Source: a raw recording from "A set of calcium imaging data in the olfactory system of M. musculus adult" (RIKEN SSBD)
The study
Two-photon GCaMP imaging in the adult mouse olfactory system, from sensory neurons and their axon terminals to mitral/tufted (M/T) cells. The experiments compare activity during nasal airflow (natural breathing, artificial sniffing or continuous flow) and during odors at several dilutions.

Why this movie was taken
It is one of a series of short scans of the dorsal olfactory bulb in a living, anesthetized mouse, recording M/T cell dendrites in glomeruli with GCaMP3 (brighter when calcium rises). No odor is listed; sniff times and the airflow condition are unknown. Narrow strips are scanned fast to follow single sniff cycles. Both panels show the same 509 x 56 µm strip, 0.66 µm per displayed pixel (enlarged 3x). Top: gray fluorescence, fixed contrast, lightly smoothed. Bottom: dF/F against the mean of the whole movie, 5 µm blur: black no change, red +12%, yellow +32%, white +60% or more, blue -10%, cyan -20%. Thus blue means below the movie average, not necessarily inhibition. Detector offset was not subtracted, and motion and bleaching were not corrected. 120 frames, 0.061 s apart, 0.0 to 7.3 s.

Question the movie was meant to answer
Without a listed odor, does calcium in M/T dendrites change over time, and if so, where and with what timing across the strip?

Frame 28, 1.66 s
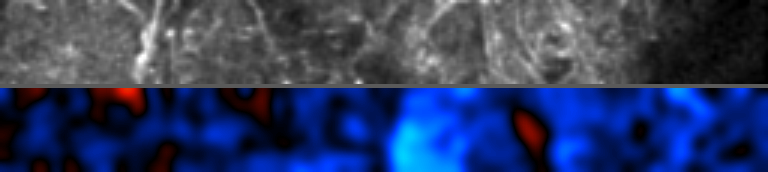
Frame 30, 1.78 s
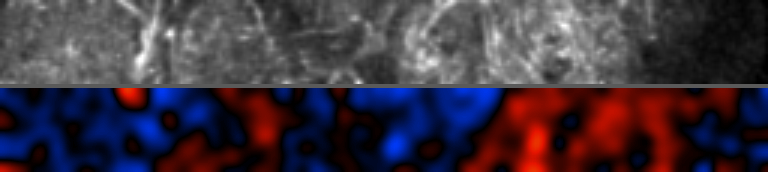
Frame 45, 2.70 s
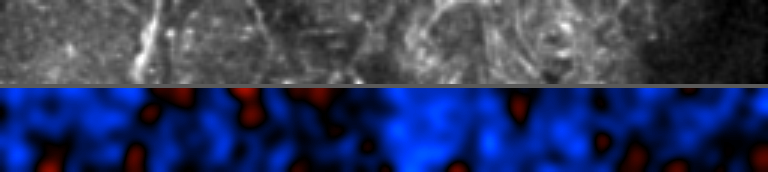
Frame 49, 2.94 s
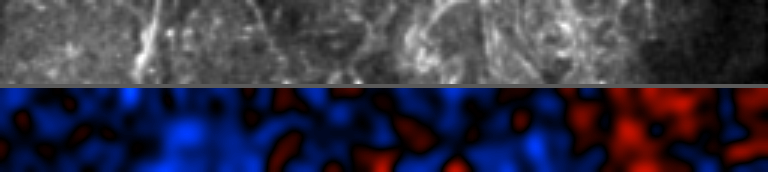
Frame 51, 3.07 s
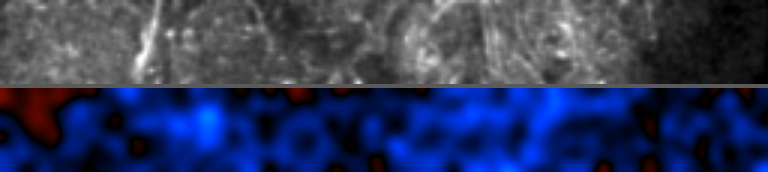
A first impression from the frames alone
Slow handover: tufts dominate early, looping dendrites dominate late. Seen: at 1.41-1.78 s the tufts pulse while the looping dendrites sit about 10% below average. By 5.40-5.83 s, and again at 6.63 s, the looping dendrites are about 9-18% above average while the outer tufts are at or below average. The outlines brighten in place. Inference: tonic excitation or inhibition between neighbouring glomeruli (short-axon or periglomerular cells) may shift the balance over seconds, so that one glomerulus gains as its neighbour loses. The notes describe the drift of the looping dendrites but not this reciprocity. A slow tilt of the focal plane is the main alternative.

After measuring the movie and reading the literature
One glomerulus changes slowly; neighbour does not trade
In one 7-second scan of a resting mouse olfactory bulb, one glomerulus dimmed and later brightened while its neighbour stayed nearly flat, so a see-saw between the two is not supported, although a weak one could not be ruled out.

First, what could not be tested: there is no red channel, axial record, sniff trace, drug or repeat of this field. And the test for a see-saw is weak: an opposed swing of 3% would be found about one time in five, 5% about two in five to one in two, and 8% in 75-93%. My first draft claimed that 3% would be seen; that was wrong.

The looping dendrites do change. Their unit averages 9.5% below its mean at 1.0-1.8 s and 6.2% above it at 5.2-6.7 s, with frame values close to the reader's. The rise fills mainly one block about 50 um wide, while regions to its left gain about 3 points. Sideways movement is about half a displayed pixel at most, and the same fine structure brightens. A local calcium change fits best; focus or blood is less likely but open.

The neighbour does not visibly trade. The tufts change by -1.3 points over the same windows. Over the whole movie the slopes are opposed, +1.06 and -0.84% per second, which is what the reader saw. But the tufts' fall is mostly in the first second, when all regions fall: from 0.98 s the slopes are +2.00 and -0.16, and from 2.46 s both are positive. The start excess is in all 12 windows here and in movie 85 and is mixed in movie 70. Dividing by the whole-movie mean then paints the tufts as low later. Below 1 Hz the two traces correlate at +0.15 after onset. When loops change by more than 5%, tufts move the other way in 195 of 389 overlapping window pairs. After removing the shared signal the whole-movie value is -0.21, p 0.28. In two other strips, 0 of 5 tested pairs trade significantly; the closest is r -0.36.

Both units share a rhythm near 2.8 Hz, about 48 degrees apart. Whether slow brightening is a sum of stronger pulses is unsettled: filtered amplitude grows, but single-pulse amplitude tracks the slow level only moderately (r 0.44) and large pulses come at 1.8 and 2.2 s, just after the low period.

In kind this is known. Adjacent rat mitral cells burst independently on a shared respiratory rhythm (PMC4254087). Respiration-linked M/T fluorescence occurs in clean air (PMC3610170), and significant lateral inhibition comes from about 5% of spots on average (PMC6367436). The source paper was not available. I conclude that one glomerulus changed on its own, about 70%; reciprocal exchange is about 10%.

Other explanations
1. Reciprocal inhibition between the two: about 10%. Against: r +0.15 after onset, tuft-per-loop slow coefficient +0.07 (rough block-bootstrap 95% -0.15 to 0.51). For: opposed whole-movie slopes; power too low to exclude a swing of 5% or less. 2. Slow axial focus tilt: about 8%. Against: mostly one block, stable pattern; no axial measure or red channel. 3. Blood or absorption: about 4%. Against: 17.2% in bright, 12.1% in dim pixels, though undersubtracted offset could give this. 4. Lateral motion: about 1%; 9% of loop variance. 5. Scan-start transient: explains most of 'tufts lead early' (first 8 frames +2.9 to +16.6% in 12 of 12 windows here and +6.4 to +15.6% in 12 of 12 in movie 85; mixed, -3.4 to +10.0%, in movie 70), not the loops' rise. Remainder, about 7%: other causes.

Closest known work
Nearest, PMC4254087 (opened, passages): rat mitral cells burst spontaneously, asynchronously even between adjacent cells, on a shared respiratory rhythm; the pair shown had no evidence of direct interaction, although its doublet-firing periods were mutually exclusive. Same: independent slow changes on a common rhythm. Differs: single units, urethane rat, bursts >100 s. Left as new: only that a whole glomerular tuft does it over seconds, once. PMC3610170 (opened, passages): respiration-locked M/T GCaMP2 signals in clean air; summation proposed for awake sniff bursts; anesthetized rate there about 0.8 Hz, unlike 2.8 Hz here. PMC6367436 (opened, passages): about 5% of surrounding spots give significant inhibition, but up to 51% in some neurons and weak inhibition is wider; evoked, not spontaneous. PMC3166066 (opening only) and PMC7304284 (opening only): source of spontaneous activity; short-axon-cell circuits.

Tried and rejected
Reciprocity. Lateral motion. Withdrawn: my first statement that a 3% see-saw would have been seen; that used one phase and no significance limit, and a check gives 19% power. Not counted: detrended correlations (+0.40 from 0.98 s), since detrending removes the very handover claimed. Against my reading: opposed whole-movie slopes; -0.21 whole-movie residual; -0.45 between adjacent windows after subtracting the strip mean, which forces negative values (25-54% of non-adjacent pairs below -0.4); -0.50 at a 16-frame lag, one of seven, untested. Early and late windows were taken from the reader, hence chosen after looking. Display: dF/F against the whole-movie mean makes an early low and a late high offset each other within a region, and makes a flat region with an early transient look low later; the gray trace agrees with the colour panel (r 1.00) but both come from the same data. Duplicates none, clipping about 0.03%. A check failed and was rerun as 15.

